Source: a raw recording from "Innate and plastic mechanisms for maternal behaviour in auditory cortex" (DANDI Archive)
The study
Isolated mouse pups emit ultrasonic distress calls, and virgin females can come to retrieve them while co-housed with a mother and litter. The authors imaged calcium in excitatory or inhibitory auditory cortex neurons of female mice during pure tones, pup calls and calls morphed faster or slower, asking how much call sensitivity is innate and how experience and oxytocin shape it.

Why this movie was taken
It is one of many recordings made to compare responses across animals, cell types and sounds; nobody chose it for what it shows. It is in vivo two-photon imaging of right auditory cortex in a pup-experienced (co-housed) C57BL/6 virgin. One grey panel shows a calcium indicator (type not recorded) in excitatory neurons; cells brighten as calcium rises with firing. Calls with changed inter-syllable intervals, apparently a set based on prototype call 71b, were played; sound times are not stored. The 58.62 s excerpt (230 frames, about 0.26 s apart) comes from raw frames 1714-1947 of 2020. A 5-frame (1.3 s) running mean and spatial smoothing blur brief events; fine flicker is photon noise. Motion and bleaching are uncorrected, contrast is fixed, scale is unknown, and the picture may be rotated or mirrored.

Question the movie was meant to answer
Do excitatory neurons change their calcium signal while calls of different tempo are played, and if so, which cells and when?

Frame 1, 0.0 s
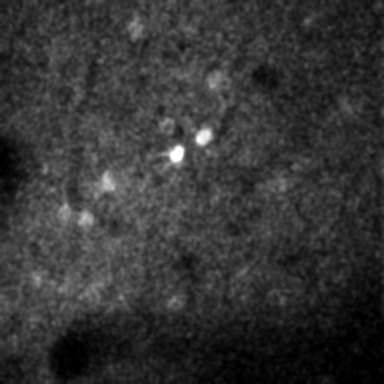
Excitatory neurons of the right auditory cortex sit here in a dense felt of dendrites and axons, whose indicator gives the diffuse glow between the cell bodies. Sound reaches such cells through the auditory thalamus and local cortical connections; when they spike, voltage-gated channels admit calcium, the indicator brightens within a fraction of a second, and it dims more slowly as pumps clear the ion. The experiment asks whether changing the gaps between pup-call syllables changes which neurons fire in a female that has lived with pups.

At this moment, few neurons stand out. Two neighbouring somata are far brighter than the rest, and one shows thin processes, probably proximal dendrites, leaving its cell body. That may mean ongoing firing, but a single frame cannot separate it from heavy indicator expression or chronically raised calcium in an unhealthy cell; the brightest soma is also saturated, so further rises there could be hidden. Several dimmer somata, including a cluster of three farther along the same diagonal, sit only modestly above the neuropil, as weakly active or weakly labelled cells would. The dark, unlabelled gaps are probably blood vessels, or their shadows. No sound response can be judged until later frames supply a baseline.

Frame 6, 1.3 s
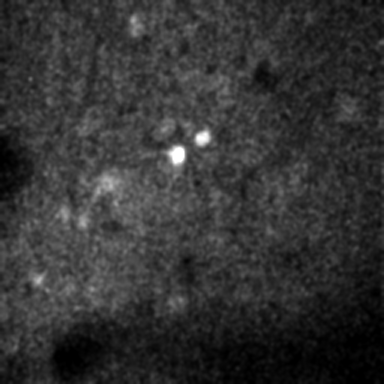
The tissue has probably shifted in depth under the focal plane, and no neuron shows a convincing calcium response. The brightest neuron loses most of the sideways dendrite seen earlier while a different, downward process comes into view beneath its soma. Dendrites cannot grow or retract in a second, so the imaging plane is more likely cutting the same cell at another level. Elsewhere, one dim soma beyond the bright pair fades into the neuropil, the nearest member of the three-cell cluster blurs as a thin process appears beside it, and a small cell body near the dark lower region sharpens. These mixed gains and losses progress together over the second, as brain movement from breathing, posture or slow drift could produce.

Calcium decay could still contribute to the fading soma, but it would not explain the changed outlines. The bright pair stays bright throughout, which fits heavy labelling or sustained calcium better than a brief sound-evoked burst.

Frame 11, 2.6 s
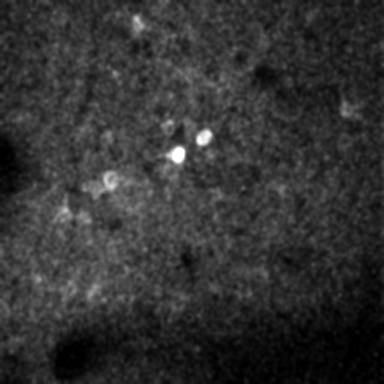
The imaging plane is still moving through the tissue, now exposing the inside of a neuron rather than a clear burst of firing. The nearest cell of the three-cell cluster changes from a hazy patch to a crisp ring with a dim centre by 2.3 s. Indicators of this kind are usually kept out of the nucleus, so the ring is probably cytoplasm around a weakly labelled nucleus, cut near the cell's middle. A calcium rise could add to its brightness, but would not by itself create this outline. A small soma beside the bright pair also resolves into a partial ring. Across the field the arrangement of cells keeps moving away from the opening one, so the brain is settling at a new depth rather than coming back.

The small cell near the dark lower region, which had brightened by about half at 1.3-1.5 s, has since lost about 40% of that peak. It may have slid out of focus, or be clearing calcium after a short burst; with the plane moving these cannot be separated. Both bright somata stay bright, giving no sign of a response to the calls.

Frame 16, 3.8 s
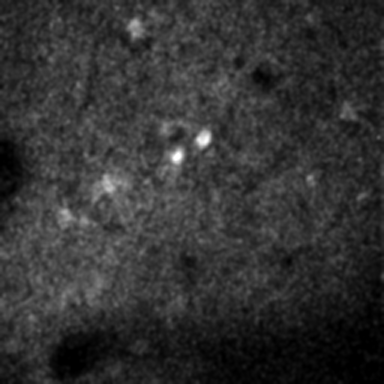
The brain slips partway back toward the depth it showed at the start, between about 3.1 and 3.8 s, and this makes any change in firing hard to read. As it does, the cluster cell's nuclear ring dissolves into a haze by 3.3 s and a faint ring-shaped soma just beneath the bright neuron comes into view around 3.3-3.6 s before blurring again.

The brightest neuron loses about a third of its signal from 2.8 s, its saturated profile shrinking and its sideways dendrite stub disappearing. A slice nearer the cell's edge would do this. Yet the neuron was brighter than this at the opening depth, so a return toward that depth does not fully explain the loss, and calcium clearance may contribute.

A small soma well beyond the bright pair emerges from the neuropil after 2.8 s and is brighter by 3.8 s. Calcium entering with spikes would look like this, but so would a cell coming into focus. The second bright neuron does not change. No call response can be separated from this motion.

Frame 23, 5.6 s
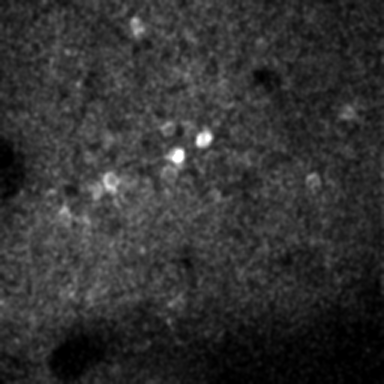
Two neurons brighten as the brain moves back to the depth it held near 2.6 s, so firing and refocusing are tangled together. The return of the plane shows in the nearest cluster cell, which changes from haze to a crisp cytoplasmic ring between about 4.4 and 5.1 s.

The small soma well beyond the bright pair, still rising at 3.8 s, reaches its peak near 4.6-5.1 s as a ring around a dim nucleus and has begun to fall by 5.6 s. A rise and fall of this shape suits calcium entering with spikes and then being cleared, but the moving plane means a better cut could also light it. The brightest neuron dips until 4.4 s and then regains nearly half as much again by 5.6 s, its profile widening and its dendrite stub returning. Renewed calcium entry would brighten soma and dendrite together, as would a fuller slice.

The second bright neuron shows a faint paler patch, but its centre stays about as bright as its rim, so it gives little evidence that the nucleus is free of indicator. Little moves after 5.1 s.

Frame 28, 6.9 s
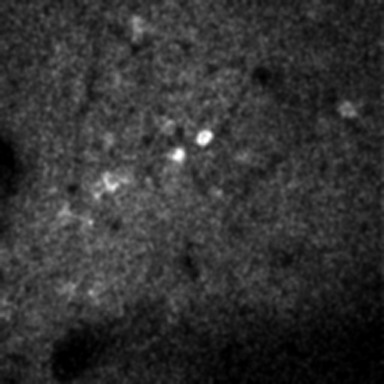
The brightest neuron and the small soma well beyond the pair both dim while the brain is almost still in depth, so calcium clearance becomes a likelier cause than before. From 5.6 to 6.9 s the brightest neuron loses about a quarter of its signal as its saturated profile shrinks, and the small soma sinks back into the neuropil, ending the rise that began at 2.8 s. Some residual settling of the tissue continues, which may be why the ring-shaped soma beneath the brightest neuron also softens, so a change of slice is not excluded for either cell.

The second bright neuron briefly looks like a ring around a paler centre, but that centre is nearly as bright as the rim, and photon noise alone can carve such a shape. An almost filled nucleus is worth noting: in mouse cortex, neurons whose GCaMP6m nucleus-to-cytosol ratio exceeded 0.8 were classed as nucleus-filled and responded less well (PMC9699699). Out-of-focus cytoplasm and saturation of the rim could flatter this comparison, so it is only a hint of heavy loading.

The nearest cluster cell keeps its ring, and no other soma changes by more than the noise.

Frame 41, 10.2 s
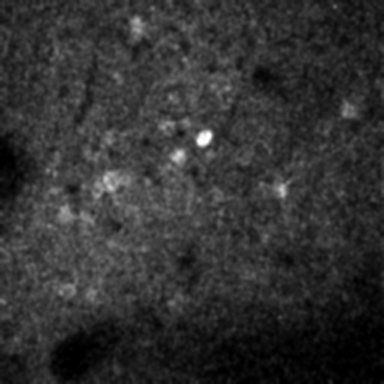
One neuron beyond the bright pair has probably begun to fire, giving the strongest candidate response so far. It lifts slowly from the neuropil after about 8 s, then climbs quickly from 9.5 s and stands out by 10.2 s with thin processes, probably dendrites, radiating from its soma. Calcium entering with a burst of spikes would light soma and dendrites together. The tissue slides a little sideways between about 7 and 9 s, but the other cells keep their outlines and the depth stays nearly constant, so focus is a poor explanation for one cell rising alone.

The brightest neuron goes the other way. Apart from a small bump near 9.0 s it fades by a further 30% or so, and leaves saturation after 9.2 s without shrinking much. With its neighbours unchanged, slow calcium clearance is the likeliest cause, so my early view of it as steadily bright needs revising.

The nearest cluster cell's ring and the paler patch of the second bright neuron flicker only as much as photon noise would make them. With sound times missing, the new rise cannot be tied to a call.

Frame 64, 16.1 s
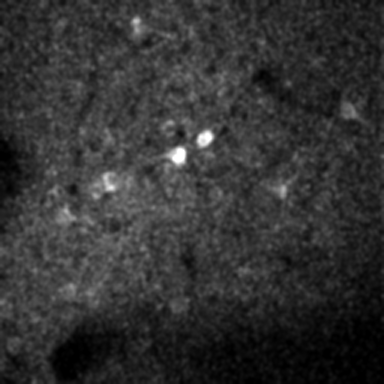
Two neurons have probably just fired together, giving the clearest calcium response so far. The brightest neuron keeps dimming until about 14 s, as slow calcium clearance would produce, and then roughly triples and returns to saturation between 15.6 and 16.1 s, its sideways dendrite brightening with it. Voltage-gated calcium entry during a burst could fill both compartments this fast. The neuron with radiating dendrites turns upward within the same few hundred milliseconds, as far as the running mean allows.

That second neuron has been active for most of the interval: it stays high from about 10 to 12.5 s, dips near 13.5 s, rises again at 14-14.5 s, dips at 15.6 s and then joins the new rise. Repeated bursts with partial clearance between them would give this pattern.

The second bright neuron and the ring-shaped cells near it do not change beyond photon noise, and the depth of the tissue is steady, so a plane shift does not explain these rises. I now think the brightest neuron's early brightness was largely calcium from previous firing. A shared input, whether a call or an internally generated burst, could drive both cells; without sound times neither can be chosen.

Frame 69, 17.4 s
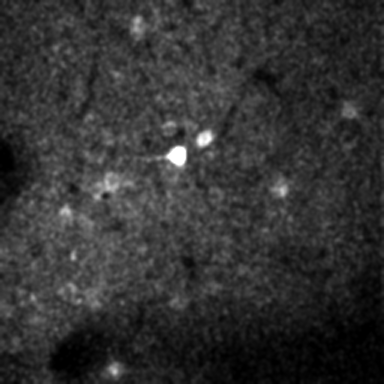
A small group of neurons and processes is active together, and the tissue holds its depth while it happens. The brightest neuron reaches its peak near 17 s as a smooth teardrop tapering into its sideways dendrite, the shape of a pyramidal cell; the dendrite brightens and lengthens with the soma, as calcium entry along it would produce. The neuron with radiating dendrites peaks at almost the same time, 16.9 s, and has started to fall by 17.4 s.

Beside the dark lower region a third soma, invisible at 16.1 s, appears from 16.4-16.6 s and climbs steadily to 17.4 s. Its rise trails the first two by somewhat less than a second, although the running mean blurs the order. Several bright spots also light up in the neuropil near there, one from 16.4 s and others from 16.9 s; they are probably pieces of dendrite or axon, belonging to the third neuron or to cells outside the plane.

The second bright neuron and the cluster cells stay within photon noise, so this is firing in a few cells rather than refocusing. A call could recruit such a set, but so could spontaneous activity: in mouse auditory cortex, neurons also show correlated activity that is spontaneous (PMC6968873).

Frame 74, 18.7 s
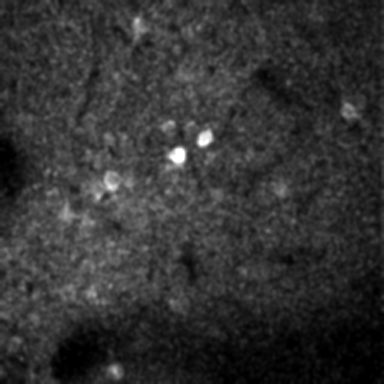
The neurons that rose together are now clearing calcium, each at its own pace. The third soma, beside the dark lower region, is the last to peak, at about 17.7 s, and shows a thin process leaving it; by 18.7 s it has lost a quarter of its signal. The neuron with radiating dendrites, which peaked earlier, falls by nearly half over the interval.

In the brightest neuron the sideways dendrite drops to baseline by about 18.5 s while the soma stays saturated and shrinks only slowly. A thin dendrite has more membrane for its volume and so can clear calcium sooner than a soma, which fits this order; the saturation hides how far the soma has really fallen. The bright spots in the neuropil near the dark region fade by 18.7-18.9 s, again faster than the cell bodies, as small processes would.

The depth of the tissue is steady and the cluster cells' outlines vary only as photon noise would make them, so recovery after firing explains the interval better than a new slice.

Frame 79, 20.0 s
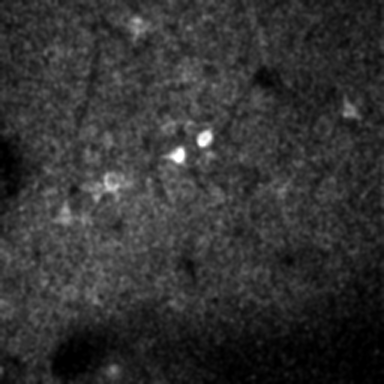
The brightest neuron may have fired again, more weakly, before its first calcium load had cleared. Its decline almost stops between about 19.2 and 20.2 s, and over the same second its dendrite stub next to the soma brightens again. A few further spikes would raise calcium in both, holding the soma up and relighting the base of the dendrite. The effect is small, close to the limit set by photon noise, and the soma is still saturated, so I hold this loosely.

The other members of the earlier event simply continue to recover. The soma beside the dark lower region loses another third of its signal, and the neuron with radiating dendrites fades to less than a third of its peak, both without a new rise. The second bright neuron and the cluster cells show no change beyond noise, and the tissue is not moving in depth. The dimming of the soma beside the dark region is therefore calcium clearance rather than defocus.

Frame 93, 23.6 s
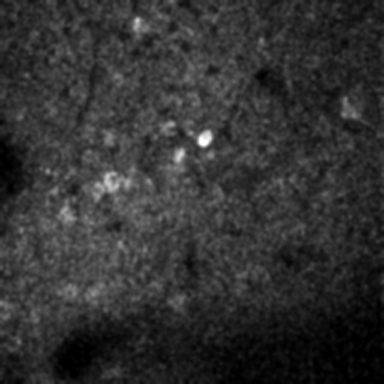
The brightest neuron is losing most of its signal for the second time in this excerpt, by calcium clearance after firing. Most of the fall comes between 20.5 and 21.5 s, after the slow stretch before it; the soma leaves saturation by 21.2 s and then dims gradually to less than half its 20 s level by 23.6 s. A decay that steepens after a pause suits a cell that had been topped up by further spikes and then stopped, although saturation had hidden part of the earlier decline.

The soma beside the dark lower region halves again over this interval, and the neuron with radiating dendrites is almost back to the neuropil, so the whole group that rose at 16-17.5 s is recovering. The soma beside the dark region loses calcium with a time constant of roughly two and a half seconds from its peak.

The second bright neuron stays bright, the nearest cluster cell keeps its nuclear ring, and the changes in the other dim cells do not exceed photon noise. Nothing suggests that the tissue moved, so a change of slice is not needed to explain the fall. No call can be assigned to the preceding bright period.

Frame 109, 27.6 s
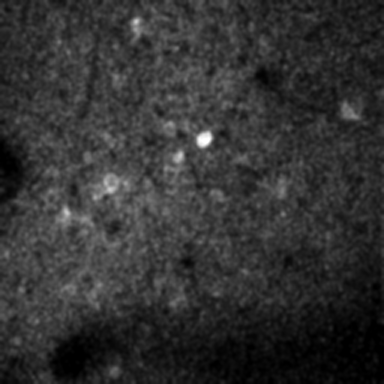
Two of the neurons that fired together earlier begin to rise together again, just as this interval ends. From about 27.1 s the neuron with radiating dendrites and the soma beside the dark lower region both lift out of the neuropil, and by 27.6 s each is clearly above its quiet level, though well short of its peak near 17 s. Matching onsets in two cells far apart in the field argue for renewed, weaker calcium entry driven by a shared input rather than for movement, and the depth of the tissue is steady.

The brightest neuron does not join in. Its soma drifts down to a low-calcium state after 23.6 s and stays far below saturation, so the same group is not recruited in full each time.

The cluster cells keep their shapes apart from flicker that photon noise alone would give, and so does the second bright neuron. A second, partial recurrence could follow a repeated call or an internal rhythm. Sound times would be needed to choose, and no response to tempo can be identified.

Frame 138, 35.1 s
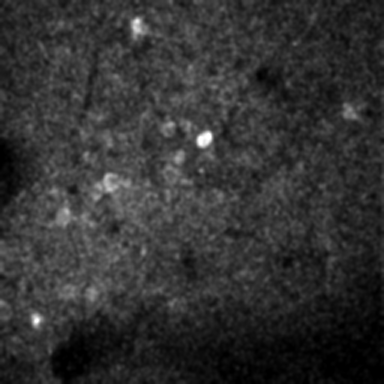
A small neuron, or a compact piece of one, beside the dark lower region fires repeatedly. It is absent at 27.6 s, emerges at 28.2 s and peaks at 29.2 s, falls to less than a third by 31.2 s, rises about half as far at 32.0-32.5 s, fades again by 33.3 s, and climbs once more from 34.0 s to a second high peak at 35.1 s. Rises within a second followed by decay over about two seconds suit calcium entering with spikes and then being cleared, and two faint somata close by stay visible through both dips.

Its first rise follows closely on the weaker shared rise of the neuron with radiating dendrites and of the other soma beside the dark region, which peak near 28 s and are close to baseline by about 30.5 s. Its last rise is shared too: a bright soma near the tissue's far edge gains about 40% from 34.0 to 35.1 s. The brightest neuron of earlier stays dim, so different cells take part each time.

The tissue is steady in depth, so focus does not explain these events. The peaks lie 2.6-3.2 s apart, which might reflect repeated calls or spontaneous bursts; without sound times neither can be chosen.

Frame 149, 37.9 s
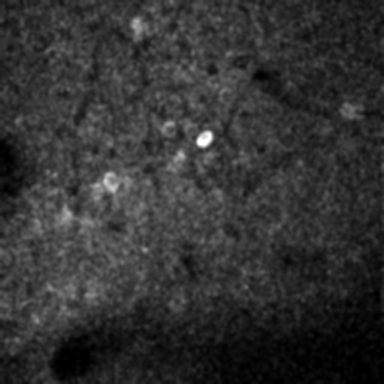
The small neuron beside the dark lower region is clearing calcium after its latest burst. Its signal falls smoothly from 35.1 s to near the neuropil by about 37.6 s, with a time constant near 1.8 s and no new rise.

The bright soma near the tissue's far edge, which had risen with it, holds its peak until 35.8 s and then returns to its usual level by about 37.5 s. Two cells on opposite sides of the field rising and recovering together make a shared, brief recruitment likely, and a common loss of focus unlikely, because the cells between them do not change. The cluster cells' rings, the two faint somata near the small neuron and the formerly brightest neuron vary only within photon noise, and the depth of the tissue is steady.

The formerly brightest neuron takes no part and remains dim, so this event draws on a different set of cells from the one at 16-17.5 s. Whether a call or ongoing cortical activity triggered it cannot be told.

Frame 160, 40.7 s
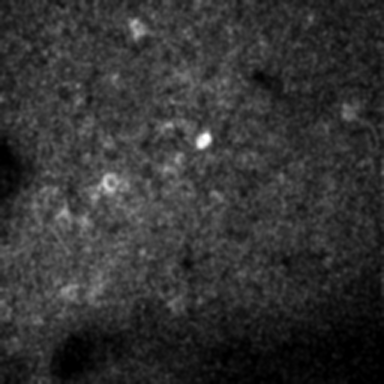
These excitatory neurons are quiet: no soma shows a calcium rise that stands clear of photon noise over these three seconds. The small neuron beside the dark lower region stays near its baseline after its last burst, with at most a flicker near 39 s, and the other cells that fired earlier are at or near their lowest levels.

The formerly brightest neuron is near its dimmest of the excerpt so far, so it has not fired another strong burst. The second bright neuron stays bright, its centre about as bright as its rim, which again points to heavy labelling or sustained calcium rather than to a response.

The tissue holds its depth but slides slightly sideways from about 40 s, a movement too small to bring different cells into view. The changing outlines of the cluster cells' rings need no biological explanation beyond the small number of photons collected from such dim cells. If calls were being played here, they drove no visible response in these neurons.

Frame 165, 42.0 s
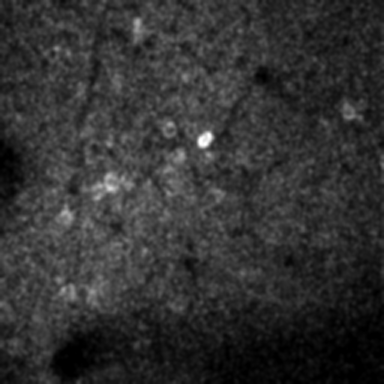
Nothing in this short interval shows a neuron firing. No soma rises above photon noise: the cells active earlier, including the small neuron beside the dark lower region, remain at baseline, and the formerly brightest neuron is still far below saturation.

The tissue, which had slipped slightly sideways, moves back by about 41.7 s without a change of depth. The arc beside the bright pair and the nearest cluster cell do look different from frame to frame, but their signals stay constant within noise, so there is no evidence that the plane crosses them at new levels or that calcium has changed.

The second bright neuron stays bright with no more than a faint paler patch. Quiet stretches like this one set the baseline against which the earlier rises stand out, and they give no identifiable response to the calls.

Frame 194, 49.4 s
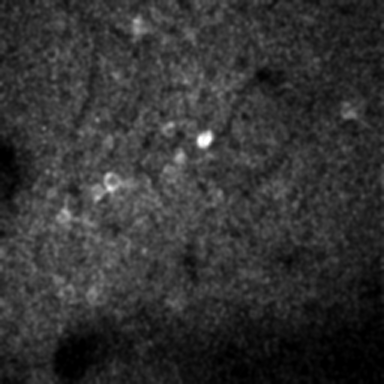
These excitatory neurons pass about seven more seconds without a clear calcium burst, and the brain holds them at a steady depth while they do. The neurons that rose earlier in small groups all stay near baseline, and the formerly brightest neuron remains far below saturation, at about a fifth of its peak near 17 s, so its strong activity has not recurred. The somata beside the dark lower region show no new rise and no fall larger than photon noise.

The rings of the cluster cells seem to open and close, and the second bright neuron's centre seems to fill and clear, but changes of this size are what photon noise makes in cells with so few photons; their average signals are constant.

Sparse activity of this kind is expected: in the auditory cortex of awake rats, sounds typically drove high firing in fewer than 5% of neurons at any instant (PMC2214813). Weak responses of one or two spikes could still be lost in the noise and the running mean.

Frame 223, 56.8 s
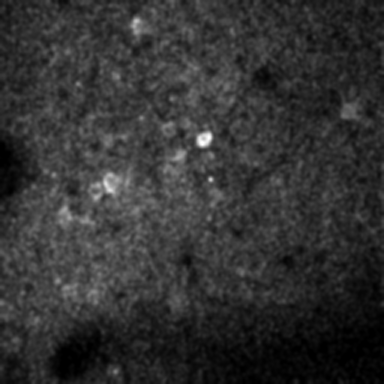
A small process and one neuron become active at the end of a long quiet stretch. The compact spot below the second bright neuron glimmers from about 54.5 s, is distinct from 55.8 s and peaks at 56.8 s. Its small size suggests a piece of dendrite or axon, and a local calcium rise is likelier than a process crossing the plane, because the tissue holds its depth. By 56.8 s the soma beside the dark lower region, which fired near 17.7 s and more weakly near 28 s, is also starting to lift from its baseline.

The formerly brightest neuron stays in its low-calcium state, now for more than 30 seconds, so its early activity was a bout that ended rather than a steady response to every call. Changes in its outline, and in the cluster cells' rings, do not exceed photon noise.

The second bright neuron is unchanged. On average its centre is about as bright as its rim, unlike the nearest cluster cell with its clearly dimmer nucleus, so it may be filled with indicator. No tempo preference can be assigned.

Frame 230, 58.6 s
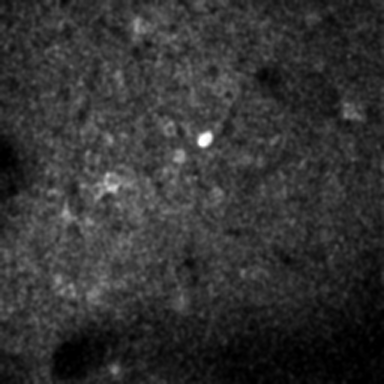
The excerpt ends with the soma beside the dark lower region firing again. It climbs from 56.8 s to a peak near 57.9 s, a little over half the size of its rise at 17.7 s, and has begun to fall by 58.6 s, the fast rise and slower decay expected of calcium entering with spikes and being cleared. The spot below the second bright neuron fades over the same seconds and is gone by about 58.4 s, completing a brief calcium rise in what is probably a dendrite or axon.

The tissue holds its depth. The cluster cells' changing outlines stay within photon noise, and the formerly brightest neuron remains far below saturation and takes no part. The second bright neuron stays bright.

Overall, the excerpt shows brief calcium rises in a few neurons, sometimes shared: the group at 16-17.5 s, two of its members again near 28 s, the small neuron from 28 to 35 s with a partner in its last rise, and this soma alone at the end. None can be tied to call tempo.

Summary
Sound reaches these excitatory auditory cortex neurons through the thalamus and local connections. When they spike, calcium enters and the indicator brightens, then pumps clear the ion more slowly.

The brain carried the cells through the focal plane only during about the first 7 s. After that the depth was steady apart from small sideways slips, and the flicker of the dim cells' nuclear rings was no larger than photon noise makes. Against that background a few neurons changed strongly. The brightest neuron dimmed from about 6 to 14 s, returned to saturation at 16.1 s, peaked near 17 s, and decayed to a low level by about 24 s, where it stayed. A neuron beyond the bright pair was active from 9.5 to 14.5 s and peaked at 16.9 s. A soma beside the dark lower region rose after them, from 16.4 s to a peak at 17.7 s, as did several bits of dendrite or axon. Those last two neurons rose again, weakly, near 28 s, and the soma once more at 57.9 s. A small neuron on the other side of the dark region peaked at 29.2, 32.5 and 35.1 s; a soma at the far edge joined its last rise. The second bright neuron stayed bright throughout.

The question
Yes in part: some excitatory neurons clearly change their calcium signal while calls are played, but no response to calls or to tempo can be shown, because sound times are missing. The best-supported events are the group rise at 16-17.7 s, the weaker shared rise near 28 s, the small neuron's three rises from 28 to 35 s, and the soma's rise at 57-58 s. All occur while the plane is steady, and most cells stay silent through each. Changes before about 7 s, including a small soma beyond the pair that lit up from 2.8 to 6.7 s, are mixed with real movement. Saturation hides the size of the brightest neuron's burst, the running mean blurs the order of onsets by up to about a second, and weak responses could be missed.

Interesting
1. Three neurons far apart in the field rose within about a second of each other at 16-17 s, and two of them rose together again near 28 s. A call could recruit such a set, or it could be spontaneous, since mouse auditory cortex also shows correlated spontaneous activity (PMC6968873). I am confident that the rises are calcium, and have no evidence for the trigger. Many trials with sound times, silent trials, pupil size and running recorded would separate these.

2. The second bright neuron never responded, and on average its centre is about as bright as its rim, whereas the nearest cluster cell has a clearly dimmer nucleus. It may be filled with indicator; cortical neurons with nuclei filled by GCaMP6m responded less well (PMC9699699). Tonic firing, saturation and out-of-focus light are alternatives, so confidence is low to moderate. Lower gain, a calcium-independent second label and a cell-attached recording would decide.

3. The small neuron's peaks came 2.6-3.3 s apart, so it may have followed repeated sounds or fired in its own rhythm. In another recording from this mouse the same cell also flashed repeatedly with the plane steady, which supports real activity. Three peaks are too few to prove a rhythm; faster imaging with call and silent trials interleaved would test it.

